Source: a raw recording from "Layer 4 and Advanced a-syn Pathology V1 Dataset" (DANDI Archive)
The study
Alpha-synuclein preformed fibrils, which seed Lewy-like aggregates, were injected into mouse primary visual cortex (V1), and neuronal calcium was later imaged there in vivo. One arm covers layer 4 at 3-6 months after injection, another a later stage in a different mouse line.

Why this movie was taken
It is one of many runs collected to follow V1 activity over time; nobody chose it for what it shows. Live Scnn1a-Cre:GCaMP8s mouse 1160, 5 months after injection; the file does not say whether it got fibrils or was a control. Two-photon imaging of GCaMP8s, targeted mainly to layer 4 excitatory neurons, brighter when they fire; aggregates are not labelled. The run is labelled DG, read as drifting gratings; stimulus times are not stored. Left: fluorescence. Right: same field, dF/F above each pixel's 30th percentile in this clip, black 0% to white +83%; fine speckle is noise, embossed edges are tissue motion. Excerpt of raw frames 474-1073 of 1500 (10 Hz), 4 averaged per frame: 150 frames, 0.4 s apart, 0-59.6 s, so brief events are blurred in time. Frames rigidly aligned (largest shift 5 px), smoothed, downsized. Spatial scale not recorded; view may be rotated or mirrored.

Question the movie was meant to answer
Which labelled V1 cells change in fluorescence during the visual stimulation run, when, and are any changes shared between cells?

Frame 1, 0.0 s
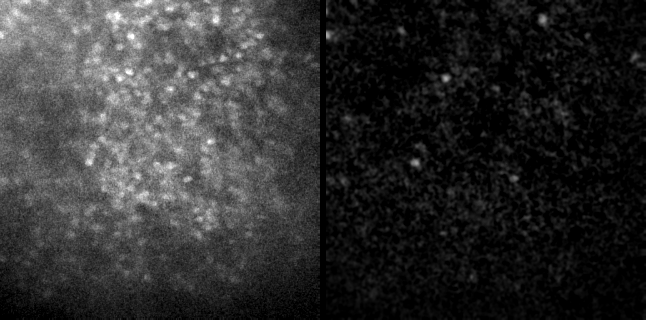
The tissue is the input layer of a mouse's visual cortex: Scnn1a-Cre has put GCaMP8s mainly into layer 4 excitatory neurons, which receive visual signals from the thalamus and from each other and pass them to the upper layers. When such a cell fires, calcium enters through voltage-gated channels, binds the sensor and brightens the soma, and the signal fades as pumps clear the calcium. Mouse V1 neurons tuned to different orientations are known to be intermingled, so a drifting grating should recruit a scattered subset, held in check by local inhibition that is unlabelled here. The run asks which cells respond and whether they do so together; with treatment unknown and aggregates unlabelled, no pattern can be assigned to alpha-synuclein.

At the start the population is mostly near its own baseline, with sparse activity. Many small, closely packed somata are visible, but only a handful stand clearly above baseline in dF/F, including three well-separated cells in the close-up. Their neighbours stay dark, so these cells were probably firing just before or during this frame, without local recruitment. Brightness in the raw image mixes sensor level, depth and resting calcium, so bright somata are not necessarily active ones. Whether a grating is on is unknown.

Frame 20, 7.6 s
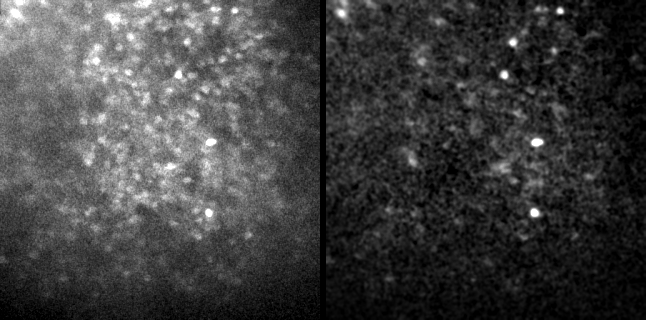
A new, widely spaced set of layer 4 neurons becomes active one after another while most of the cells that opened the clip fade. A cell at the top edge climbs from about 3 s, and one in the right-centre of the labelled patch comes on at 4.4 s. A cell below the latter rises from 5.2 s and is strong by 6.4 s; two more above follow, the higher at 6.4-6.8 s and the other at 7.2 s. Two upper-left cells had already fired and faded, one at 0.4-0.8 s and another around 2-3 s, whereas an opening cell at the left of the patch stays moderately active throughout.

The early cells of the new set stay bright for over 2 s. In mouse V1, jGCaMP8s is known to halve within about 0.1-0.2 s, and at most 0.7 s, after a visual stimulus ends (PMC10060165), so they are probably firing repeatedly. Most neighbours remain dim, which fits selective drive to similarly tuned cells kept sparse by inhibition, though spontaneous or arousal-related firing could look the same without stimulus times. Onsets spread over some 3 s do not make one synchronous burst. The field-wide haze flickers between frames, so it is not evidence of population recruitment.

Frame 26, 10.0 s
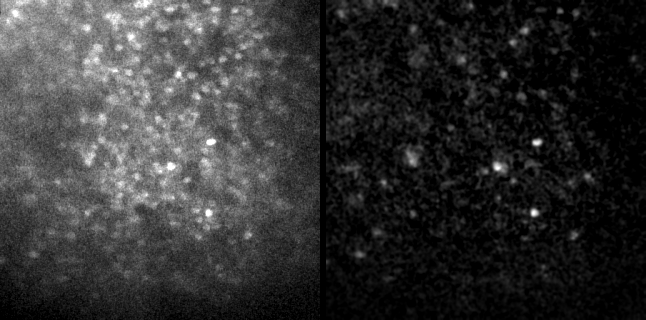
The active layer 4 set widens and then partly winds down, each member keeping its own time. A cell in the centre of the patch jumps from little more than background at 7.6 s to strong dF/F at 8.0 s, holds to about 9.2 s and then declines, still above baseline at 10.0 s. That fits a spike burst followed by continued but dwindling firing, since the sensor itself clears faster than this. A weaker signal touching it rises with it and could be a coactive neighbour or its own dendrites. A cell in the right of the patch fires only at 8.0-8.4 s and is largely gone by 8.8 s, the shortest burst here.

The top-edge cell drops sharply by 8.0 s, and the higher of the two upper cells fades over the next two seconds. The right-centre cell and the one below it do not wane: both stay about 50-70% above baseline to 10.0 s, and only the falling field haze makes them look dimmer. They are probably still firing steadily, so drive to them has not ended. Responses overlap but are individually timed; a grating change cannot be confirmed.

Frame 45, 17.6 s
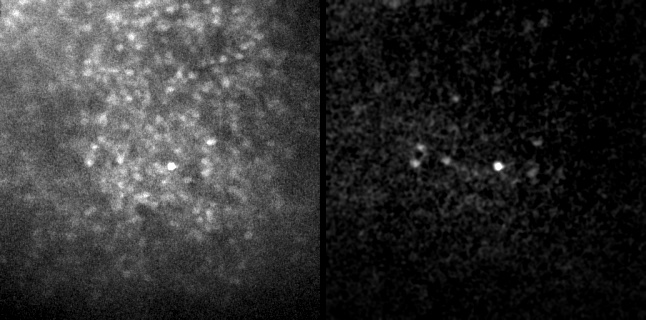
The sustained layer 4 response ends and activity passes to other cells, but one neuron takes part twice. The right-centre cell and the one below it stay elevated through 12.4 s, then step down; the lower is near baseline by 16.4 s and the upper not far behind. A decline over 3-4 s is too slow for calcium clearance alone, so their firing probably tapers off. Two cells at the right of the patch fire meanwhile, one about 12 s and its neighbour about 12.8 s.

A cell in the upper patch and a distant one near the lower margin both switch on at 13.2 s. The upper one roughly doubles its fluorescence at 14.0-14.4 s, the largest transient so far, and both are fading by 15.2 s: a shared onset with different durations.

The central neuron rises again at 12.4 s, dips by 15.2-16.0 s, then is strongly bright at 16.8 s and stays so, implying renewed firing. Its touching companion, visible at 13.6 s, does not brighten with it, which favours a separate cell over the dendrites suggested earlier. An upper-left cell fires at the same moment, and three small somata to the central neuron's left follow at 17.2-17.6 s, so the cells probably share input in shifting combinations. Field-wide dimming at 14.4-15.6 s exaggerates that lull.

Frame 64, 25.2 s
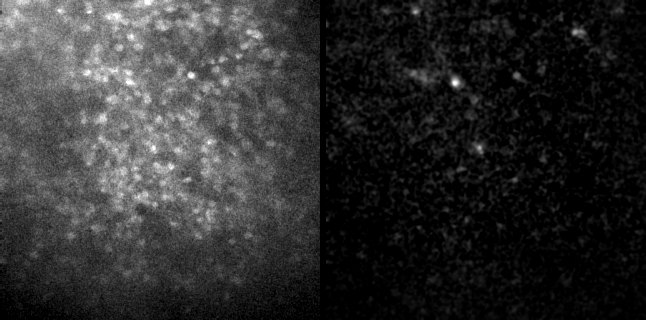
Activity in layer 4 passes through several partly overlapping groups, moving from the central neuron to cells in the upper patch. The central neuron stays strong to about 21 s and is lost after 22 s, so this episode was sustained firing. The three small somata that rose with it fade at different rates, so they shared its onset at most. A neighbour to its right comes on at 19.2 s, is strong to 20.4 s and has dropped by 20.8 s.

At 20.4-20.8 s an upper neuron and one just below the central cell switch on nearly together, with several weaker cells. The upper neuron stays high to about 23 s, the lower tapers from 22.4 s, so a common onset again gives way to separate time courses. The tissue shifts slightly at 20.4-21.2 s, which could create some of the weakest signals but not these two.

Another upper-left neuron fires twice: it jumps up at 22.0 s, sinks to about half that by 24.4-24.8 s, then jumps higher at 25.2 s. Separate bursts, rather than one slow build-up, suggest it was driven anew. A cell at the upper right rises more gradually from 22.8 s and holds at 24-25 s. Such differences favour shared input filtered by each cell's own tuning and inhibition, though spontaneous firing remains possible. Field-wide dimming at 22.8 s hides weaker responses.

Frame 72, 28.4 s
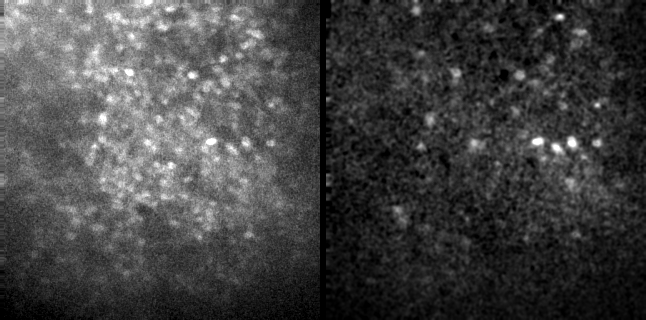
Layer 4 goes from scattered firing along the upper patch to its most synchronous recruitment so far. The upper-left neuron fades through 27.2 s, so its firing was waning, but the apparent lull is largely field-wide darkening: a top-left cell is strong from 25.2 s, and a cell at the upper right jumps up at 26.0 s and keeps brightening to 28 s. Then three neighbouring neurons on the right of the patch, near baseline at 27.2 s, start to rise at 27.6 s and are all strongly bright at 28.0 and 28.4 s. Their onset within 0.8 s implies near-simultaneous bursts, probably from common thalamic or recurrent input outpacing local inhibition.

Unlike the earlier scattered groups, these active cells lie side by side. One of them is the right-centre cell that fired without the other two for about 10 s early in the clip, so the three are not locked together; a particular input seems to have engaged them jointly.

A cell just above the fading upper-left neuron also rises by 28.0 s, and a few weaker somata join by 28.4 s. Tissue motion at 28.4 s makes those weaker signals and the raised haze uncertain, but the three main cells already stood out at 28.0 s. Movement and arousal could have contributed as well as a grating.

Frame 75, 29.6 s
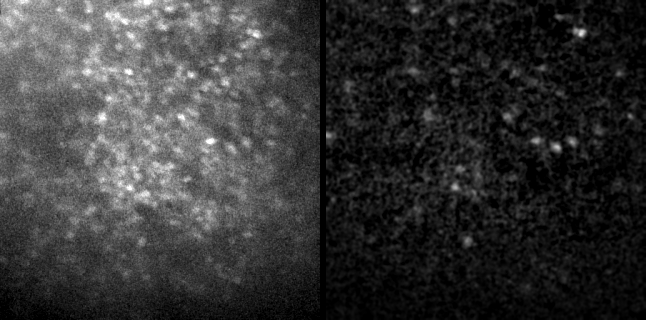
The synchronous burst on the right of the layer 4 patch is ending, but the three neurons that rose together do not fall together. Allowing for the fading haze, the right-centre cell has lost about half its signal by 29.6 s and the right-hand one about a quarter, while the middle one has hardly changed. Common input could explain the shared onset; the staggered offsets suggest that adaptation, tuning or local inhibition then ends firing in each cell separately. A fourth soma beside them stays visible at 28.8 s and then fades, supporting its real, weaker participation despite the motion at 28.4 s.

Activity continues elsewhere. A cell at the far right and one near the lower margin both come on at 28.8 s, and one in the lower patch jumps up at 29.2 s, where it largely remains at 29.6 s. At the upper right, one neuron steadily loses signal while its neighbour strengthens, so they are driven separately. Field-wide dimming at 29.6 s exaggerates the quiet.

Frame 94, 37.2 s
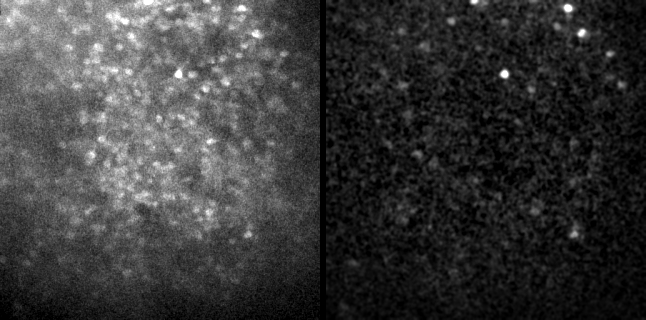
Layer 4 has moved from the brief clustered burst to sustained firing in a few scattered neurons. The three neighbouring cells on the right still carry a weak signal at 32.0 s but no longer stand out as a group by 33.6 s, so their firing has largely stopped.

Within about 1 s, between 32.8 and 33.6 s, an upper-patch neuron, a cell at the right of the upper margin and a distant one at the lower right all turn on and stay up to 37.2 s; a far-right cell had begun at 32.4-32.8 s. The upper-margin cell doubles its fluorescence and the upper-patch neuron holds or slowly brightens, which implies repeated spiking with calcium entry matching or outpacing clearance. A left-hand cell that comes on with them is mostly gone by 36.0 s.

At the upper right, one neuron dips at 32.0 s and returns to full strength at 33.2 s, as the distant cells come on. The neuron above it, bright at 30.4-30.8 s, instead fades for good; the signal that appears in that corner at 33.2 s is the upper-margin cell, a different soma. The near-coincident onsets and the one recovery suggest shared drive, probably common visual or arousal-related input; no grating onset can be confirmed.

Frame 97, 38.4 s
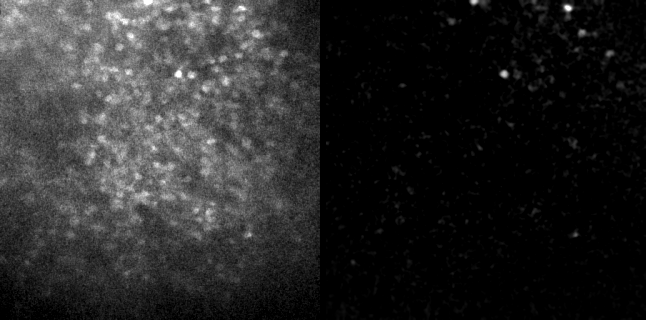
The scattered layer 4 group mostly keeps firing, with a modest drop in some members and no clear replacement recruited. The upper-patch neuron is strongest at 37.6 s and slightly lower at 38.4 s, still far above baseline. The lower-right cell loses about a quarter of its signal and remains active, although it looks almost gone. These small declines fit slightly reduced spiking; they are not the end of the response.

The two bright neurons at the upper right differ: the one at the upper margin stays near its maximum throughout, while the one below steps down by about a quarter between 37.6 and 38.0 s and then holds. Any shared drive therefore does not act equally on both; tuning, adaptation or local inhibition could trim one cell's firing.

The whole field darkens from 38.0 s, and this accounts for most of the apparent quiet. A soma beside the upper-patch neuron looks brighter at 38.4 s, but its dF/F is too faint to call it active.

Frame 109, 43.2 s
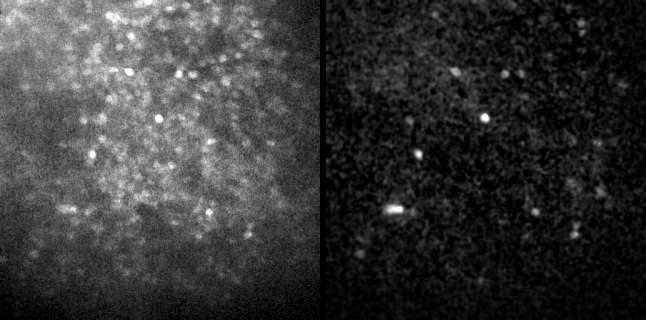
Layer 4 activity is handed over from the upper patch to a new, scattered group recruited over about 2-3 s. The upper-patch neuron first dips moderately at 39.2-40.0 s, brightens again at 40.4-40.8 s, then falls to about half by 41.2 s and further by 42.4 s. It probably paused and spiked again before losing its drive. The persistent cell at the right of the upper margin also fades steadily from 39 s.

As they decline, a cell at the lower-left margin comes up from 40.0 s, and another at the lower left and the first of a close pair at the lower right at about 40.8 s; the second of the pair follows at 41.6 s, and it is the cell that had fired with the upper-patch neuron from 33.2 s. A left-edge neuron is strong from 41.2 s, while a central one is faint until 41.6 s, strong at 42.0 s and brightest at 43.2 s, which fits repeated spiking. The signal at the lower left also grows and becomes two-lobed, probably as an adjoining cell joins. These cells stand out even when the field darkens at 42.4 s. Overlapping but staggered onsets suggest shared drive filtered by individual tuning; a new grating or arousal could supply it.

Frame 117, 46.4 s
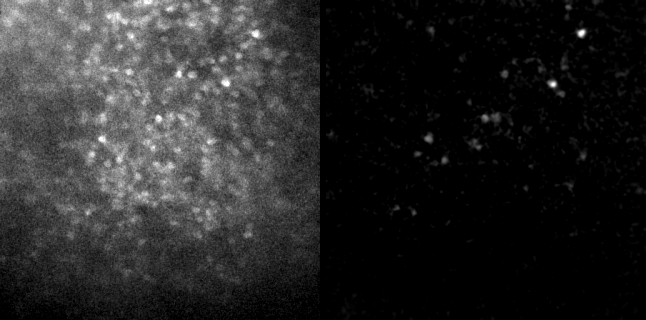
Layer 4 activity passes from the previous group to a few neurons at the upper right and left of the patch. The lower-left pair, the left-edge neuron and the central neuron decline together from 43.2-43.6 s and are low by 45.2 s. A decay over nearly 2 s is slower than the sensor's own, so their firing probably tapered on a common loss of drive; their onsets had been staggered by more than a second.

One upper-right neuron strengthens from 43.6 s and stays strong, probably through repeated spiking. A second, below it, is not evident at 45.2 s but up at 45.6 s and strong at 46.0 s, so its burst began within 0.4 s. A cell just above the left-edge neuron jumps up at 45.2 s and another nearby at 45.6 s; their signals then overlap and fade side by side, so these close neighbours are coactive with a short delay, not firing in turn.

The central neuron is briefly outshone by a neighbour at 45.2 s, then brightens again at 46.0 s, suggesting renewed firing, though a small focus shift could contribute. Staggered onsets again favour selective drive over one common burst. Field-wide darkening at 46.4 s exaggerates the quiet, but both upper-right cells stand out regardless.

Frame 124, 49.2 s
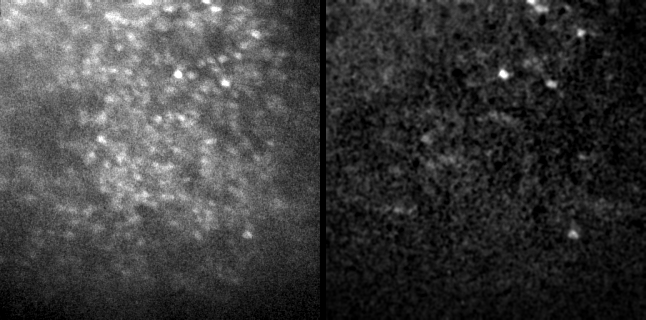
Layer 4 re-engages a sparse set of widely separated neurons while the left and central cells wind down. The upper-patch neuron and the distant lower-right cell, both low at 46.8 s, rise together at 47.2 s and are strong by 47.6 s; the same two came on together at 33.2 s, so they probably share an input. A top-edge cell is also up by 48.0 s. All three remain bright to 49.2 s, when a soma touching the top-edge cell joins. Near-coincident onsets followed by sustained signal suggest shared drive and repeated spiking.

The lower of the two upper-right neurons fades by 47.2 s and is strong again at 48.0 s. That dip occurs as the field haze rises, so field darkening cannot explain it; a pause and then renewed firing is likely. The upper one stays strong to 48.4 s, then weakens. The central pair and left-hand cells were already fading by 46.8-47.2 s, fitting reduced firing. Their later faint signals, and the broad haze at 49.2 s, coincide with tissue displacement and are not evidence of wider recruitment.

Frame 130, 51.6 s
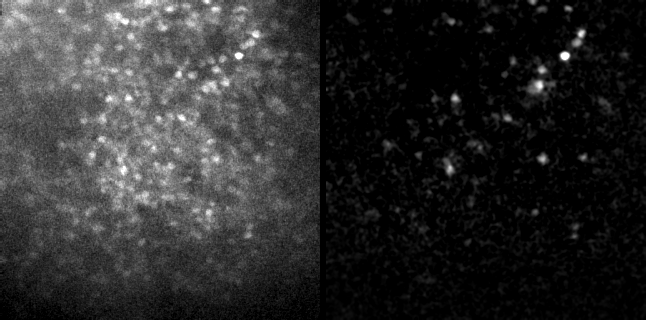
Layer 4 swaps one active set for another within about 1.5 s, with the largest shared onset of the clip so far. The upper-patch neuron and the distant lower-right cell fall from 49.6 s, and the upper-patch cell's right-hand neighbour drops at 50.4 s; all are low by 50.8 s. Their similar offsets fit a shared loss of drive, although softened focus at 49.2-50.4 s exaggerates the drop.

At 50.8 s a left-hand neuron, two close neighbours at the upper right and a far-right cell are strongly bright, and the uppermost right-hand cells recover with them. About a dozen somata scattered across the patch turn on within 0.8 s, more than chance overlap of independent cells would give, which suggests new common input, possibly a grating change or arousal. Recruitment then staggers: a lower-left cell and a right-centre one emerge at 51.2 s and grow, while another upper-right neuron jumps to very bright only at 51.6 s. The left-hand neuron holds its level to 51.6 s; only the darkening field makes it look dimmer.

Inactive somata regain about a tenth of their contrast as focus returns, so this may account for the weakest newcomers. It cannot produce the strong onsets or the late jump, which occurs against a darkening field.

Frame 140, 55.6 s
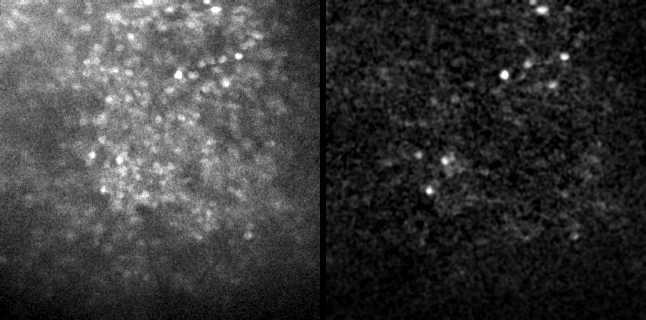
Layer 4 lets the previous group go and recruits a new scattered set in steps. The right-centre cell and the left-hand neurons fade through 52.8 s, consistent with dwindling firing, although field-wide darkening at 52.0-52.8 s exaggerates the lull.

The upper-patch neuron is only faint at 53.6 s and up at 54.0 s; the left-edge neuron, last active at 41-45 s, is faint at 54.0 s and strong at 54.4 s, when a top-edge cell also jumps up. These distant cells therefore start within about 0.4 s of one another, probably on shared drive. Their courses then differ: the upper-patch cell is still brightening at 55.6 s, implying repeated spikes, while the left-edge one has slipped to a little over half its peak but remains active. Two of its neighbours come on at 55.2 s, so recruitment is again staggered.

The very bright upper-right neuron dims by 54.0 s but recovers and stays active throughout, bridging both sets, perhaps through broader tuning or sustained input. Rising haze from 54.4 s is not population recruitment; the sharp somata stand well above it.

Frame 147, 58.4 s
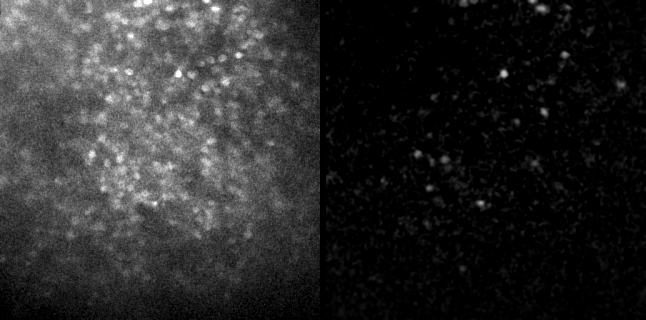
Layer 4 hands activity from the left-hand cells to a new, scattered group while the upper-patch neuron fires through the transition. That neuron stays strong to 58.0 s, probably by repeated spiking. The lowest left-hand cell fades from 55.6 s, fitting calcium clearance, whereas the left-edge neuron near it strengthens by 56.0 s and persists to 58.0 s, so these close cells do not share a time course.

A central neuron, at most faint at 56.4 s, is strong at 56.8 s and weaker by 57.6 s, suggesting a short burst. Between those two frames its right-hand neighbour and a distant cell at the lower margin of the patch both switch on, and a weaker far-right cell appears. Their near-coincident onsets, just after the central burst, favour common input reaching separated cells with different delays, though spontaneous firing is not excluded.

Field-wide darkening at 58.0-58.4 s exaggerates the final fade, so it does not show that these cells stopped firing together.

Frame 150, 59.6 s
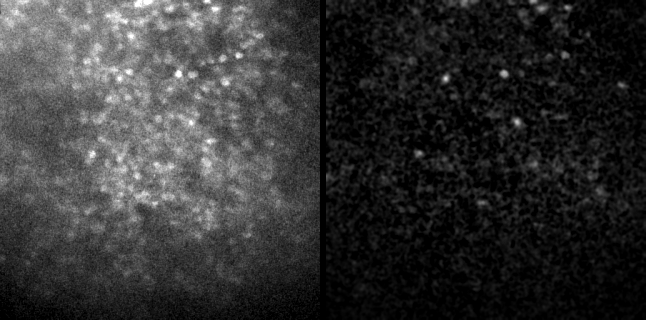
Layer 4 ends the clip still passing activity between single neurons, with no population-wide burst. The upper-patch neuron drops by about a third at 58.8 s and then holds, and the left-edge cell also persists at a reduced level, so both are probably still spiking more slowly. A right-centre cell peaks at 58.8 s and fades by 59.6 s, fitting a short burst.

Between 59.2 and 59.6 s, an upper-left cell and a central one both become strong, suggesting near-coincident bursts. The upper-left cell is one of those that opened the clip, so neurons return to activity after tens of seconds of near silence. The central cell, the one that fired at 56.8 s, was weak to faint before this, while its right-hand neighbour drops from clear to near background in the same step. That drop could be a burst ending, since the sensor can clear within 0.4 s, but a small focus shift may contribute.

Across the clip, sparse, shifting groups share some onsets but rarely whole time courses, consistent with common input filtered cell by cell. Without stimulus times, grating responses cannot be separated from spontaneous or arousal-related firing.

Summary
Layer 4 excitatory neurons pass thalamic and recurrent input to the upper layers. Their firing admits calcium, which brightens GCaMP8s until pumps clear it. In this movie the population stayed sparse, and activity passed between small, shifting sets: of roughly 100 somata with clear transients, about 8% were up at a typical moment and never more than about a fifth. Scattered neurons came on in staggered order from 4.4 to 8.0 s, and the longest-lasting tapered off by about 16 s. A central neuron fired repeatedly, last from 16.8 to about 21 s. Three adjacent neurons rose together at 27.6-28.0 s, then declined at different rates. An upper-patch neuron and distant cells held multi-second signals from 33.2 s. New sets followed at 40-42, 47.2 and 50.8 s, the last with the most shared onsets. The upper-patch neuron returned at 47.2 and 54.0 s, lasting to the end. Episodes usually lasted about 3 s, far longer than the sensor's known half-decay in V1 (PMC10060165), so most probably reflect continued firing. Selective input held sparse by unlabelled inhibition would produce this pattern, but neither was measured.

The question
The movie answers this partly. It shows which cells changed and when: scattered somata across the labelled patch, with signals lasting from under a second to several seconds. Some changes were shared beyond chance overlap: about a dozen separated cells switched on within 0.8 s at 50.8 s, partly helped by returning focus, and a smaller set at 28.0 s included the three neighbours. Most sharing was of onset, seldom of whole time course; the clearest exception was the upper-patch and lower-right pair. No population-wide burst appeared. Field-wide haze and darkening, for example at 38.4 and 49.2 s, were not counted as neuronal. A spontaneous run of the same field in this mouse shows similar sparseness, episode lengths and shared onsets, so none of these features is by itself a sign of gratings. Without stimulus times, no change can be tied to a grating; with treatment unknown, none can be tied to alpha-synuclein.

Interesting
1. The upper-patch and distant lower-right neurons came on together at 33.2 and 47.2 s, and their traces correlate strongly across the clip (0.74; time-shifted controls mostly below 0.31). Yet the lower-right cell also rose alone at 13.2 s and the upper one at 54.0 s, and in the spontaneous run they did not correlate beyond chance. They may share a visual input or a passing state. Confidence is moderate for the pairing here, low for its cause. Stimulus-aligned tuning and trial-by-trial noise correlations would test this.

2. Three adjacent neurons rose together around 28 s, although most active sets were scattered. Weak clustering of similar tuning is known in mouse V1 (PMC4974656), so shared thalamic or local recurrent drive is possible; but one of the three fired without the others early on, and neighbours in general were no more correlated than distant cells. Confidence is moderate that they were coactive, low about the cause. Longer recordings with running and pupil records would show whether this recurs; holographic stimulation of one cell could test coupling.

3. Some neurons repeatedly held multi-second signals, notably the upper-patch cell. They may be broadly tuned, weakly inhibited or abnormally excitable. Confidence is moderate for persistence, low for mechanism. Targeted recordings and comparison between known fibril and control mice, with aggregates stained afterwards, would separate these.

